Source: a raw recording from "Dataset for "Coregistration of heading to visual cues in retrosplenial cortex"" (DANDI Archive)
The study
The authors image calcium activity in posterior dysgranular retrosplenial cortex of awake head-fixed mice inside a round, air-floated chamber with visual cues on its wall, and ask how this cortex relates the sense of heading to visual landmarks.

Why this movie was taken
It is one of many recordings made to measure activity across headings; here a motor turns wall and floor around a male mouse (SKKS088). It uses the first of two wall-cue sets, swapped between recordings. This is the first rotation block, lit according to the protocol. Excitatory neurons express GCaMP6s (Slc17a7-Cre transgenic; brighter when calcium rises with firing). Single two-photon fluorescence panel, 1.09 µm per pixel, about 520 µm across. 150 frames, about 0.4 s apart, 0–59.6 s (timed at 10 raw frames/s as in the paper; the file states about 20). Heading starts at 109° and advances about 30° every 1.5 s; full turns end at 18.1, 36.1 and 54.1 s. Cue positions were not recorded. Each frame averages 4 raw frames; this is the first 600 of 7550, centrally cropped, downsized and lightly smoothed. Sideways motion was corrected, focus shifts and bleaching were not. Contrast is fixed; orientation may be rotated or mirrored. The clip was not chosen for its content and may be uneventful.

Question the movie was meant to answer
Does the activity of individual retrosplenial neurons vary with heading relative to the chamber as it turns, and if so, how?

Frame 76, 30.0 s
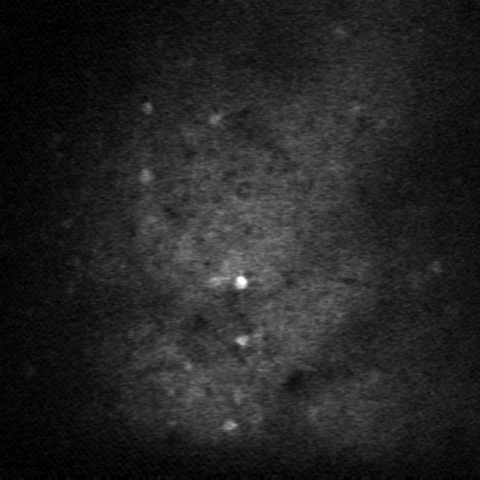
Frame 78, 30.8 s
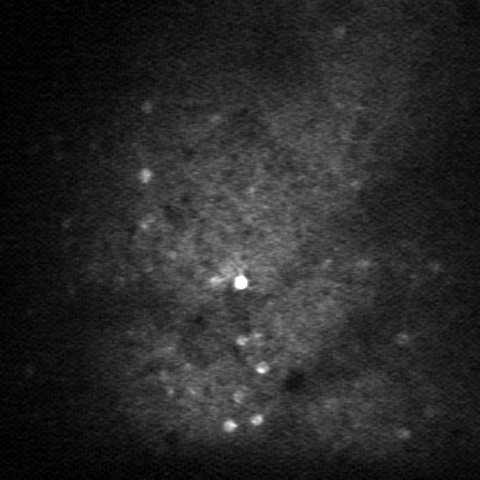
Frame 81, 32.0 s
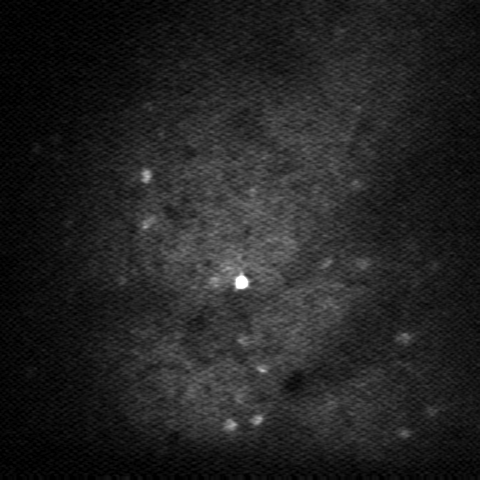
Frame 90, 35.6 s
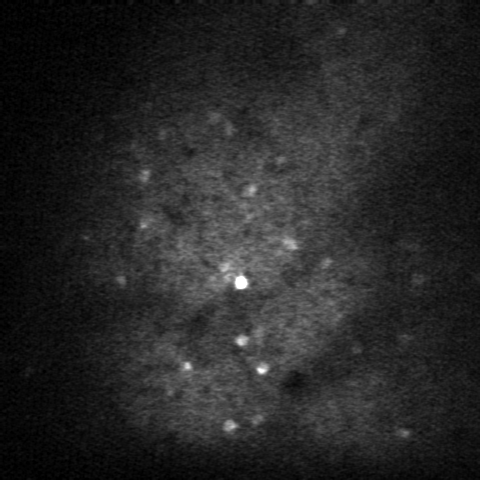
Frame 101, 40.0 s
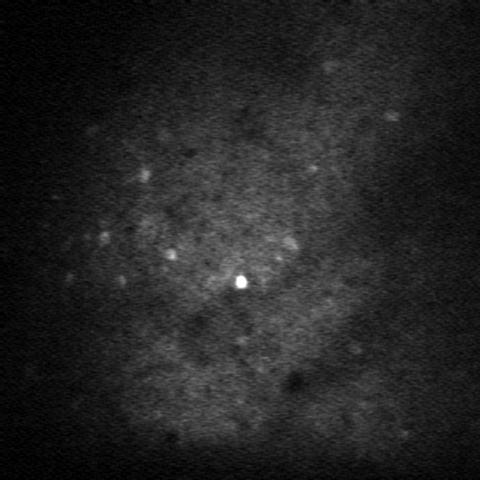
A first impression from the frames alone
A widely spaced group appears together near 25 s and again near 50 s, at nearly opposite headings. Frames: at 25.2–27.2 s the 60 µm cell, the distant soma and the persistent neuron are the main bright cells, with the fourth soma weak; at 50.8 s the same four dominate the field. Two of them, the 60 µm cell and the distant soma, were also both visible at 0.0 s. Headings are about 250–290°, then about 45°, and 109° at the start, so heading does not unite these times. In both later episodes the persistent neuron regains clipping at about the time the 60 µm cell rises (24.8 s and 50.0 s). Inference: a reactivated ensemble with shared drive, roughly every 25 s, rather than independent tuned cells. The 60 µm cell also fires near 14 s and 33 s with the distant soma faint or absent, so membership is loose.

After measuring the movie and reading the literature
Four-cell group fails; its core pair doesn't repeat
Two distant neurons rise together in this one-minute clip, but the four-cell group is not supported as a unit returning every 25 seconds, and those two did not fire together in another recording of the same field.

The question is whether four widely spaced retrosplenial neurons form a group that returns about every 25 s regardless of heading. Two tests needed for that claim came out against it, and two could not be run.

Against it first. The same field appears in a second recording of this mouse, rec_16005626. Three of the four cells can be found there, and the core pair, the 60-µm cell (A) and the distant soma (D), is uncorrelated (r = -0.11): 0 of 1 testable movies. Correlations among 40 matched cells do partly carry over (r = 0.21, p = 0.002), so persistence was detectable. Second, all four cells are jointly high in only one episode in the main clip, a number that shifted traces match 41% of the time. Movement and the full 7,550-frame recording could not be tested.

What is seen in this minute is still genuine in the pixels. At 25-27 s and 51 s the named cells are bright as described. A and D, 242 µm apart, correlate at 0.78, in both halves, whatever the region size or background correction. They share four episodes, at about 0, 26, 34.5 and 51 s, which are not 25 s apart. Joint frames exceed chance (p = 0.009-0.026); joint episodes do not (p = 0.13-0.61). Focus, drift and neuropil do not explain this.

Membership of the other two is weak. Over the whole clip the fourth soma (F) and the persistent neuron (P) do not correlate with A or D. Yet F follows A after 20 s (0.61) and strongly in the second half (0.87), having been anticorrelated in the first. Of 12 cells strongly active in each named episode, only A and D are shared.

Selection is the main concern. Of 8,228 pairs, 306 are at least as correlated as A-D; every one of 500 shifted datasets contained such a pair. More recurrent long-range pairs than shifts give were found in 6 of 6 movies, including one with a constant recorded heading.

Heading was dismissed too firmly: peaks of A and D cluster near 45-85° and 277°. But responses are missing on other laps and fits are not significant (p = 0.15, 0.91).

The nearest paper opened, PMC8376248, describes stable and transient co-active ensembles in visual cortex. The source passages read study heading, not co-activity.

Verdict: a within-clip correlation of one pair, with loose late company, not a recurring ensemble. Its cause is untested; nothing new is established.

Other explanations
1) Reactivated four-cell ensemble about every 25 s. Against: 1 joint episode at z=0.5, 4 unequally spaced A-D episodes, A-D absent in the other recording; population similarity of the two epochs without the four cells is 0.06, and the best-matching late epochs are 33.6 and 50.8 s. For: the late A-D-F correlations; D has autocorrelation 0.73 near 25 s, but A only 0.13. About 2%.

2) Heading or landmark tuning, perhaps two-peaked. For: A peaks at 45, 277, 76, 46°, D at 276, 277, 85, 46°, so 'heading does not unite these times' is too strong. Against: missing responses on other laps; R² not significant (A 0.32, p 0.15; D 0.20, p 0.91); A-D r 0.77 after regressing heading. As contributor 30%, as sole cause 7%.

3) Movement or arousal. Not testable: no behavioural record is in the movie. Field mean does not rise at either episode. As contributor 30%.

4) Focus, drift, neuropil. Structure correlation about 0.9 (0.86 at 48 s), tracking A 0.20 and D -0.06; shifts at most 0.4 px; r unchanged by ROI or neuropil setting. Under 5%.

5) Chance and selection. Sufficient for the foursome; for A-D the expected false fraction at its r is 0.13-0.17, and the non-repeat raises it; about 35-40% (inference).

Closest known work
PMC8376248 (opened, passages): nearest. Co-active layer 2/3 ensembles in awake mouse visual cortex, tested against circular shifts. Same: recurring co-activity tested by shifting, repeat sessions. Differs: visual cortex, long sessions, days of tracking; it finds stable and transient ensembles. What is left as new here: nothing established.
PMC10082791 (source, opened): same preparation, heading tuning and bimodal cells; no co-activity analysis found.
PMC10932540 (opened, passages): retrosplenial and thalamic heading signals drift together; 12% of retrosplenial units are head-direction cells; freely moving mice.
PMC5557927 (opened, passages): sparse retrosplenial population code on a belt, many active 'non-place' cells.
PMC9761682 (abstract only): symmetry drives multidirectional tuning in rat retrosplenial cortex; bears on rival 2 only.

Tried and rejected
First coordinates in a check were misplaced by the panel label offset; its named-cell traces are discarded, its shift check kept. My earlier report said the same-mouse movies show different fields; registration proved that wrong for rec_16005626. My earlier statement that F simply is not a member is narrowed: it is uncorrelated over the whole clip but correlated late. Cell c122 correlates with A and D through one event only. Cell c35 (23 µm from A) correlates with both only in the second half (0.79, 0.87; first half 0.28, 0.11) and is not counted; c35 and P have no unique match in rec_16005626. P clips for most of the movie. F-P covary (r 0.57) here but not in rec_16005626 (r -0.01), where P's match is uncertain.

Could processing have made it? Four-frame averaging and smoothing: not likely, since averaging cannot link cells 242 µm apart and r is 0.77 without my temporal smoothing; unaveraged frames were not available. Excerpting: yes, it could create the apparent recurrence, since this is 600 of 7,550 frames, holds 4 joint episodes and starts with one whose onset is unseen; dropping the first 4 or 20 s leaves r at 0.78 and 0.84.

